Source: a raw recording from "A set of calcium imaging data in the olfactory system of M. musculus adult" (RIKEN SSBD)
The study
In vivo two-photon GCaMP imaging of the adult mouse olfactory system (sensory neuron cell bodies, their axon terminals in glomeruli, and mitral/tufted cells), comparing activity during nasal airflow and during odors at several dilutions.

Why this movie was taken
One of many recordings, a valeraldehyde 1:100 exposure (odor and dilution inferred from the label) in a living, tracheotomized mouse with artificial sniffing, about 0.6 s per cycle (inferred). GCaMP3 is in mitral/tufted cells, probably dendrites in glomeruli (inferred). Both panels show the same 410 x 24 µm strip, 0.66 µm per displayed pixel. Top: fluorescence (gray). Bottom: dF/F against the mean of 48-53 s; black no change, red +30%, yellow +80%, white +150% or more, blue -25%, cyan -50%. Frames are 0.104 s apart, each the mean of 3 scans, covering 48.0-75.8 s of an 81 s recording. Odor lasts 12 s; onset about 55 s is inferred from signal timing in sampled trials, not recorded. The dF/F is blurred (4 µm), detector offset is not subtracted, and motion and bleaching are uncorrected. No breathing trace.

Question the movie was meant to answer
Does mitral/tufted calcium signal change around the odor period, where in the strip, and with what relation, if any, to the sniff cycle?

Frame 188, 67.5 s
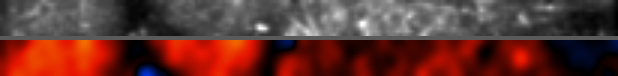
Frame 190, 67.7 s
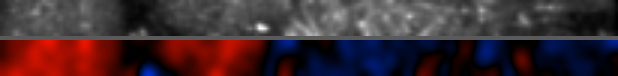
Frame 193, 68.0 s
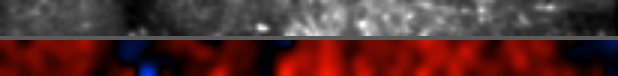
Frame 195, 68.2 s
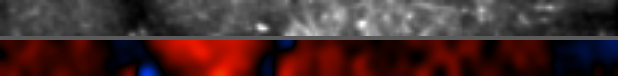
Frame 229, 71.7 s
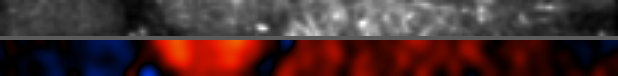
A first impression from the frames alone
One silent sniff at presumed odor end, then sniff-locked activity that regrows for several sniffs before fading. The first glomerulus peaks at 66.95 s, misses the next sniff although the stretch crests normally at 67.4 s, then answers again with 22% at 68.2 s, growing to about 33% at 69.4-70.0 s and shrinking to 11% by 75.4 s. Simple clearance of residual odor should fall steadily and not dip to a missed peak and then regrow. A short offset inhibition or adaptation that lifts over about 2 s, on top of slow clearance or an airflow response, is my guess. A valve or flow change at odor end is a serious alternative.

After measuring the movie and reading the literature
Smell unit skips one sniff, then answers again
In four of four repeat recordings of one spot in one mouse's smell centre, a unit excited by an odor gave little or no response to the first sniff after the presumed odor end, answered again over the next two or three sniffs, and then slowly faded.

The tests that would settle the cause could not be run: no blank-valve trial, odor sensor, flow log or sensory-terminal movie exists here. What can be settled is the observation.

In 4 of 4 trials of one glomerulus, the sniff after the presumed odor end draws little or no response, the following sniffs draw a renewed one, and this fades over about 8 s. In the main movie the glomerulus peaks at 66.92 s, is missing at the next sniff while the stretch to its right crests at 67.40 s, returns at 68.20 s and is largest at 69.4-70.0 s. The trials share strip, odor and dose: repeatability, not independent biology.

Fitted as sniff transients, the missed sniff is -0.07 to -0.11 and the third 0.52-0.75; planted transients are recovered at 57-84%. Removing the stretch's rhythm leaves 0.00-0.04. One freer fit gives 0.20 in movie 13, so there 'strongly reduced' is safer. The rise from missed to third sniff is clear in 4/4; growth from second to third is clear in 2/4. Motion, saturation and frame averaging do not explain it.

The returning activity has odor timing: its lag behind the stretch is 0.04-0.06 s before odor, 0.12 s in odor and 0.14-0.15 s just after, drifting back toward baseline. This favours residual odor over plain airflow (inference).

Did the odor itself dip? The neighbour on the left is still driven in the missed sniff and declines from there in 3 of 4 trials, strongly only in movie 11 (0.39, 0.31, 0.17). In the main movie it goes 0.04 then 0.10, a small dip and return, against my reading. The stretch's crest intervals also lengthen at odor end, to 0.60-0.63 s against 0.60 (SD 0.009-0.015), so a valve or flow disturbance remains a serious rival (about 23%).

The best reading, about 60%, is a brief loss of sensitivity after strong drive, lifting over two to three sniffs and unmasking residual odor. Nose or bulb is undecided.

The record has no text, and the probable source paper (Iwata et al. 2017, inferred) could not be opened. The nearest opened paper shows excitation, offset inhibition and weaker rebound in moth receptor neurons (PMC11449909). Mouse glomerular OFF responses are known at population level (PMC13066794), as is sniff-to-sniff coding of concentration decreases (PMC6397952). What is left as new is the single-sniff gap and return in one mouse glomerulus: a new case of a known kind.

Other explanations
1. Valve or flow transient: clean air at switching, then odor returns from tubing or mucus. For: R1 crest intervals at odor end are 0.627/0.628, 0.623/0.634, 0.613/0.631 and 0.624/0.604 s in movies 15/11/12/13, against 0.60 (SD 0.009-0.015, 29 others per trial); G0 dips and returns in movie 15. Against: the stretch crests normally; G0 declines without a dip in 3 of 4 trials (clear only in movie 11). The longer intervals could also be the odor-driven part of the stretch's signal ending. About 23%.

2. True OFF or rebound response of mitral/tufted cells without residual odor. For: OFF responses exist in mouse bulb (PMC13066794, PMC3578271). Against: odor-like lag; slow fade over 8 s; the glomerulus was excited during odor. About 12%.

3. Lateral inhibition from G0, lifting as G0 decays: a sub-case of the main reading. Movie 11, with the largest G0 tail, has the deepest raw dip, but recovery does not rank with G0 across trials (sniff-2 share lowest in movie 12).

4. Calcium decay hiding a normal response: rejected by planted transients.

5. Motion, saturation, spillover from the stretch: rejected.

Remaining few per cent: unlisted causes.

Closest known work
Nearest: PMC11449909 (opened by find): moth receptor neurons show excitation, an inhibitory phase at offset, then weaker rebound activity over 1-3 s after long stimuli. Same three-phase shape and similar time; differs in being insect spikes with no sniff cycle.

PMC13066794 (opened by find): mouse mitral/tufted glomeruli show OFF responses anticorrelated with ON responses, lasting seconds; mechanism left open. Same cell class and period; population-level, awake. In the passages read I saw no one-sniff gap and return in an excited glomerulus.

PMC6397952 (opened by find): mitral/tufted spike counts signal sniff-to-sniff concentration decreases, with adaptation offered as one mechanism; concentration steps, not odor end.

PMC8059884 (opened by find): glutamate input to glomeruli can return slowly to baseline after odor; no gap in the passages read.

PMC4585128 (opened by find): habituation after 30 s odor is mostly peripheral but recovers in minutes; too slow.

PMC3578271 (opened by find): OFF and rebound in juxtaglomerular cells; different cells.

PMC5719977 (opened by find): adaptation to continuous odor; nothing on offset in the passages read.

PMC11908152 (opened by find): only one irrelevant hit for the offset terms.

PMC7378796, PMC3610170, opened by find: sniff locking; the latter warns that sniff changes at odor offset can mimic responses.

Left as new: the single-sniff gap and return in one mouse mitral/tufted glomerulus.

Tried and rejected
Local-rise test on raw traces as the only gap measure: too weak (in movie 12 a planted response gives no rising frame); kernel fit used instead.
Sub-region check: consistent in three parts of G1, but the crude maximum-minus-minimum statistic is not zero at the missed sniff in movies 15 and 11 (0.13-0.27).
'Exactly zero in all four': dropped, since one fit gives 0.20 in movie 13.
Fits without the 0.06 s timing slip give the same gap (-0.12, -0.17, -0.02, -0.09).
Non-monotonic dose response as sole cause: no onset notch.
Post-odor activity as pure airflow response: wrong lag, though the pre-odor G1 rhythm is small and may be partly background.
G0 strength against G1 recovery: four trials, inconsistent.
Averaging: each frame is three scans (0.104 s), about six frames per sniff, too short to erase a sniff; 12 s of odor also precede it unaffected. The excerpt ends at 75.8 s, so the end of the fade is not seen. Display gamma and unknown black level alter amplitudes, not the presence of a peak.

